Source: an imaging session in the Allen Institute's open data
# Somatostatin cells that favour a moving patch, or disorder, over uniformly drifting dots

Somatostatin (Sst) interneurons are usually described as the cells that report sameness. They collect excitation from a wide stretch of visual cortex, grow more active as a uniform pattern grows larger, and return inhibition to the dendrites of pyramidal cells. On that account a whole screen of dots drifting one way should suit them well.

In this mouse other dot displays suited them better. Sst cells in primary visual cortex (V1) that faced a small, isolated disc of dots preferred it to the whole screen. They responded more still when that disc moved against a background streaming from front to back, as the world does when an animal goes forward. In two higher visual areas, Sst cells did favour the whole screen, but preferred dots flying in all directions to dots moving together, chiefly while the mouse ran. With nothing on the screen, they burst after eye movements. These are observations from one session in one animal, and the mechanisms offered for them are interpretations.

## The cells and what they saw

An adult male mouse, head-fixed and free to run, watched a screen for 69 minutes with no task. Two-photon calcium imaging followed 170 Sst cells: 29 in V1, 40 in the anterolateral area (AL), 57 in the anteromedial area (AM) and 44 in the rostrolateral area (RL). Each area was imaged at one site and two depths, near 150 and 280 micrometres. The four sites faced different parts of the screen, which may account for some of the differences between areas.

Small grating patches first mapped the receptive fields. Full-screen gratings followed, then two minutes of grey and two of black. The last 51 minutes held 2,024 one-second displays of bright dots on black, half a second apart. The dots filled a central disc roughly 25° across, or the whole screen, or formed a disc and a background moving in different directions. Either all the dots in a region moved together (full coherence), or 60% did, or none. The disc's size and the directions relative to the mouse assume the standard placement of the screen.

Responses below are percentage increases in fluorescence over the resting level (ΔF/F), averaged from 0.3 s to the end of the stimulus, so they include any activity that persists between displays. Counts of cells that prefer one dot display to another rest on shuffles among trials matched for time and running.

## V1 cells facing a small disc prefer it to a full screen

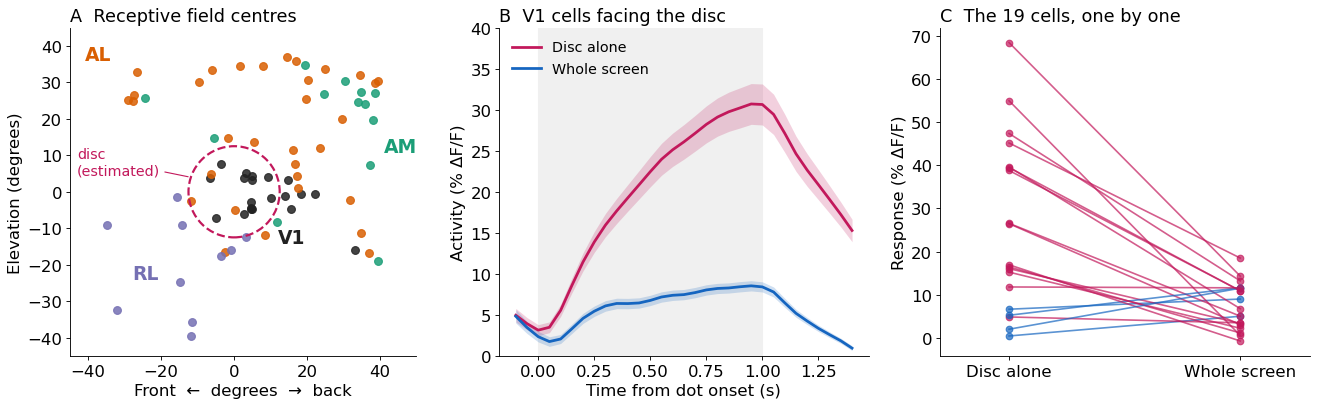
Nineteen V1 cells had receptive fields on or beside the disc, each about 20° wide. They responded to the disc alone with 25% on average, and to the whole screen with 7.5%. Thirteen reliably preferred the disc and three the whole screen. The median cell lost 72% of its response when dots filled the screen. The preference appeared at both depths, during running (72% against 18%) and, more weakly, at rest (7% against 3%). One V1 cell with no mappable field was a striking exception, nearly ignoring the disc but reaching about 500% when the whole screen moved upward.

Most AL and AM cells preferred the whole screen (69 of 97). Their mapped fields lay mostly off the disc, however, so this says little about their size tuning.

Sst cells are known for lacking surround suppression, but Dipoppa and colleagues (2018) found that it appears when a stimulus is well centred on their fields. The V1 cells here fit that result. They probably draw much of their drive from nearby pyramidal cells that are themselves suppressed by the surround.

Size as such did not silence them, since full-screen gratings drove the same cells to 49%. Brightness may contribute. A full screen of dots adds light, and on the one occasion when grey switched to black, these cells' mean activity leapt to about 300%, although they gave no such burst when the dots vanished. But brightness cannot explain the next result, in which the displays compared were equally bright.

## A disc moving against backward flow escapes suppression

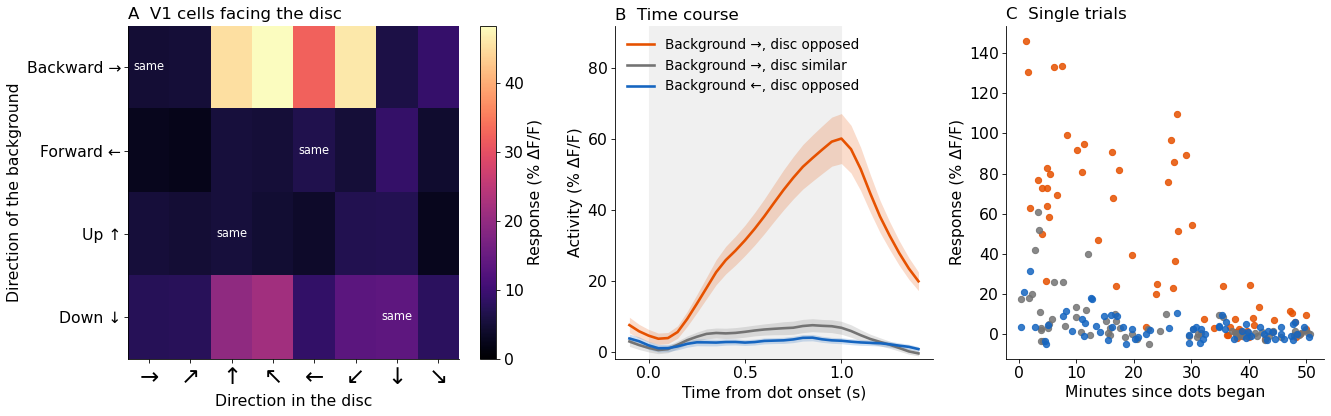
When a fully coherent background streamed backward, from the nose toward the tail, the V1 cells became very sensitive to the direction of the disc. Central motion within 45° of the background, including the uniform screen, gave 6%. A disc moving within 45° of the opposite direction gave 42%, a sevenfold difference, with 66 trials of each. Fifteen of the 19 cells showed the increase individually. No cell in AL, AM or RL did.

The mirror image did nothing. A disc opposing a forward-moving background gave only 3%, and no cell preferred it to matching motion. Opposition to an upward background was also ineffective (6% against 5%), and opposition to a downward one gave at most a small increase (16% against 12%). The cells therefore did not detect conflicting motion in general. Nor did they simply like a forward-moving disc: shown alone, forward and backward discs gave similar responses, 28% and 22%.

The effect was present at rest (25% against 1.5%) as well as during running (78% against 24%), so it needed no real self-motion. It did not seem to arise at one edge of the disc. Fields lying toward the front edge and fields lying toward the back edge both favoured the backward background eightfold or more over its mirror image. When half the trials were used to pick the best pairing, the winner always had a backward background, and it held up in the other half.

The calcium signal reached half its peak at about 0.5 s and climbed until the dots vanished. Much of that slowness belongs to the indicator: allowing for its decay, the underlying activity reached half its peak by about 0.25 s and then kept growing gradually. The response also needed clean motion, falling to 13% when disc and background were only 60% coherent. One detail spoils a simple rule of opposition: against backward flow an upward disc worked well (45%), while a downward disc did not (6%).

Other work offers two leads. Excitatory cells in the superficial superior colliculus are boosted when centre and surround move in opposite directions (Barchini and colleagues, 2018), so motion contrast is available outside the cortex. And VIP interneurons in V1, which inhibit Sst cells, strongly favour front-to-back motion in faint gratings, although high contrast suppresses them (Millman and colleagues, 2020).

My guess is that backward flow engages some such direction-biased circuit and frees the pyramidal cells that see a discrepant patch. Their sustained firing would then recruit local Sst cells, and would have to outweigh any direct inhibition from VIP cells. For a moving mouse, something that travels against the backward flow is likely to be moving by itself. These Sst cells may be supplying the inhibition that balances the cortex's response to such an object. Only one small patch of V1 was sampled, so the favoured direction could differ elsewhere in the visual field.

## Incoherent motion recruits Sst cells, most strongly in AL and AM

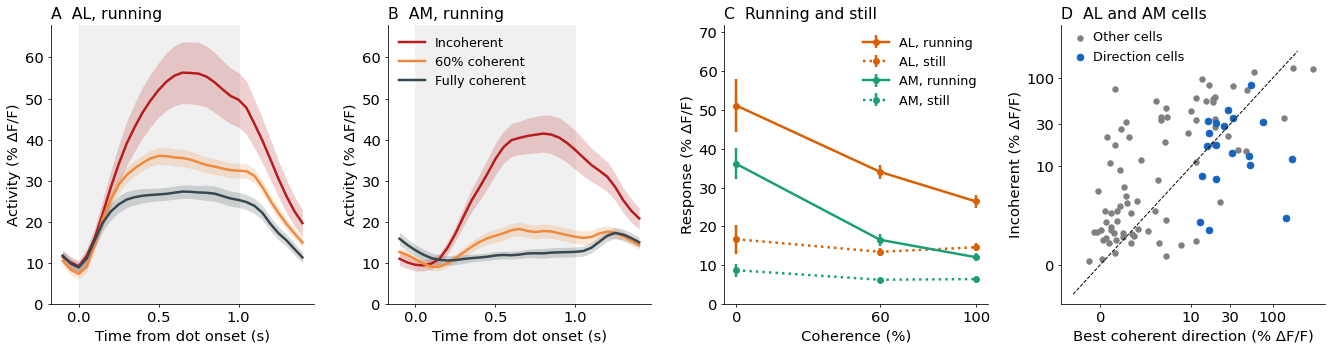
Order in a whole screen of dots lowered Sst activity. During running, AL cells responded with 26% to fully coherent dots, 34% at intermediate coherence and 51% to incoherent dots. AM cells gave 12%, 17% and 36%, and for coherent dots their average hardly rose above its level between displays. The screen gave off about the same light in each case. The other areas leaned the same way during running: the V1 cells facing the disc gave 28% to incoherent dots against 16% to coherent ones, and RL cells 5% against 2%.

Across all trials, 56 of the 97 AL and AM cells reliably preferred incoherent to coherent motion, and six preferred the reverse. Only 44 whole-screen trials were fully incoherent, 16 of them during running. The much larger comparison of intermediate with full coherence, 792 trials each counting backgrounds with a disc, pointed the same way, by 51 cells to 19.

The preference emerged after the first response. Most AL cells began alike whatever the coherence, and their average response to coherent dots reached half its peak in about 0.13 s. The extra response to disorder reached half its peak at about 0.35 s, in both AL and AM.

It also depended on state. At rest, incoherent and coherent dots gave 17% and 15% in AL, and 9% and 6% in AM, and neither difference was reliable. About a third of the cells still preferred incoherent dots at rest, but a few with a very strong opposite preference offset them in the average.

A minority behaved differently. Nineteen of the 97 cells were strongly direction selective, responding at least three times more to their best direction than to its opposite on held-out trials. They averaged 43% for the best direction, 6% for the opposite and 22% for incoherent dots. The other 78 cells responded more, on average, to incoherent dots (24%) than to their own best direction (16%).

Excitatory populations in AL and AM are known to respond especially well to coherent motion, above all in the lower visual field (Sit and Goard, 2020). Most Sst cells here leaned the other way, although their mapped fields lay mainly in the upper field. A plausible reason is that they pool pyramidal cells of every preferred direction. Coherent motion would drive one subset, which then adapts, while incoherent motion would keep many subsets active. The resulting inhibition would be strongest when the scene is noisiest, and could help create the pyramidal preference for coherence. Pyramidal cells were not recorded, so this is a guess.

## RL cells respond little to dots, and a few AM cells are silenced by them

RL cells were healthy and visually driven, with 41 of 44 responding to gratings. Yet only 14 responded to dots with a rise of more than 2%, compared with 112 of the 126 cells in the other areas. RL averaged 25% for gratings and 2.4% for wide dot fields in the first five minutes of dots. The matching values in AL were 60% and 33%.

The very first dot display did drive RL, to 30%, but the response fell to 2% within a dozen presentations, while the eye was also readjusting from darkness. The local circuit may habituate quickly, or it may prefer extended edges or a speed other than the single one shown.

Almost no cell was truly indifferent to the screen. Only four of the 170 were neither excited nor suppressed by any class of stimulus, and two of those responded after eye movements. Six AM cells, however, fell in activity during wide dot fields. One dropped to its resting level during the displays and rebounded to about 240% in the half-second gaps. It was silent on the steady black screen, so it seems to signal the dots' disappearance. Two others were active when the screen was nearly dark, with only the disc showing. One of them was active mainly at rest (234%, against 21% during running), and the other only during running (49%, against none). The Sst label thus covers cells with opposite relations to light and to movement, perhaps different subtypes, within a single field of view.

## Running raises activity and shifts the gaze

The mouse ran on 29% of dot trials. In the first half hour of dots, running raised activity during wide dot fields from 8% to 24% in the V1 cells facing the disc, from 19% to 34% in AL and from 9% to 19% in AM. About half or more of this was a raised level already present between stimuli, so it was not simply a larger visual response. RL did not gain. Running is known to increase Sst activity during visual stimulation (Pakan and colleagues, 2016), probably through stronger local excitation together with neuromodulation.

Arousal mattered without running too. In the resting mouse, AL cells responded with 30% when the pupil was wide and 17% when it was narrow. The V1 cells changed less (18% against 14%).

Running also turned the eye forward by about 9°, judging from how the V1 receptive fields moved with the pupil. That is nearly half a field's width, and it carried most of the fields further onto the disc. While the eye could be tracked well, the V1 response to the disc rose from 20% at rest to 92% during running. Gaze accounted statistically for about a third of that increase, and for almost none of the increase with wide dot fields. Some of what looks like a change in cortical gain is therefore probably a change in what falls on the retina.

## The cells burst after saccades, even on a blank screen

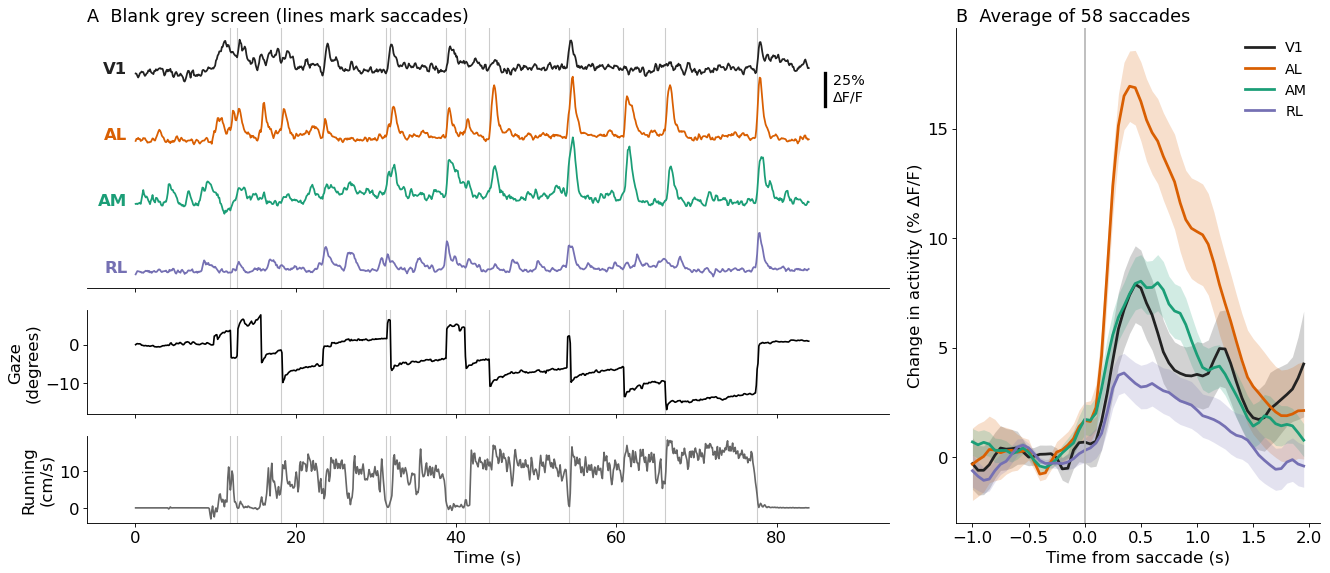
On the grey screen, Sst activity consisted of a low background broken by bursts about a second long, often shared between areas. Nine of the eleven bursts in AL and AM peaked within a second after a saccade, although such moments made up only 11% of the time.

Across 58 saccades, 12 made on the grey screen and 46 during receptive field mapping, 106 of the 170 cells were activated and three were suppressed. The saccades were typically 8° in size. AL responded most, peaking at 17% after about 0.4 s. V1 and AM reached 8%, and RL 4%. Sixteen of the 30 RL cells that barely responded to dots joined in. Nearly all saccades came with some movement of the wheel, often a start or stop of running. But the AL response was undiminished for the 29 saccades around which speed changed least, and changes of speed without a saccade brought no burst.

Saccades bring a non-visual signal to V1 from the pulvinar nucleus of the thalamus (Miura and Scanziani, 2022). A large survey found Sst cells to be the most often saccade-responsive of the cell classes tested, at 22% under a stricter criterion (King and colleagues, 2023). The bursts here could deliver a pulse of dendritic inhibition across visual cortex after each shift of gaze. They could also be visual, because a saccade sweeps the screen's edges across the retina. Sixteen similar bursts occurred on the black screen, about half of them just after abrupt changes in running. That hints at an internal source, but a black screen is not complete darkness, and the eye could not be followed well enough there to link them to saccades.

Spontaneous and evoked activity shared some structure. Pairs of cells that fluctuated together on blank screens also varied together between repeats of a dot display, with correlations of 0.35 to 0.55 between the two patterns in the four areas. They shared stimulus preferences more weakly (0.19 to 0.43). Cells with larger saccade responses also tended to prefer incoherent dots more strongly (rank correlations of 0.40 in AL and 0.29 in AM). Both would follow if these cells respond chiefly to how many of their neighbours are active at once, although shared arousal or stray fluorescence from surrounding processes could contribute.

## The responses faded late in the session

The V1 response to the disc averaged 42% in the first 30 minutes of dots and 1% in the last 20. Less running does not explain this, because on running trials alone it fell from 82% to 11%. AL responses at rest fell to about a quarter of their early size. Resting fluorescence dropped only 7% over the session, too little for bleaching to be the cause, and the AM cell that burst when the dots vanished kept about 90% of its response.

Habituation is possible. But the pupil also became hard to track, with usable video falling from 97% of the time early on to 27% late. Tear fluid or some other clouding of the eye may have blurred the image, which would hurt a small stimulus most, although tracking began to fail some 15 minutes before the V1 response collapsed. The cause is unresolved, and the fading should not be read as learning. Because the dot displays were interleaved, it cannot have created the preferences described above, though it makes the session-wide averages smaller than the early responses. In the last 20 minutes the preference for the lone disc was gone, while a trace of the response against backward flow survived (6% against none).

## What the session suggests

For the Sst cells in this mouse, a larger and more uniform dot pattern was not necessarily a better one. Those in V1 responded best to a patch that stood alone or moved against backward flow. Those in AL and AM responded best when many directions were present at once, and cells in all four areas responded after the eye jumped. One possible reading is that Sst cells follow the pyramidal activity left over once uniform dot motion has been discounted, and inhibit in proportion to it. It cannot apply to all uniform motion, since full-screen gratings drove every area strongly. Recording pyramidal and VIP cells under the same displays would show whether the bias for backward flow is inherited from them.

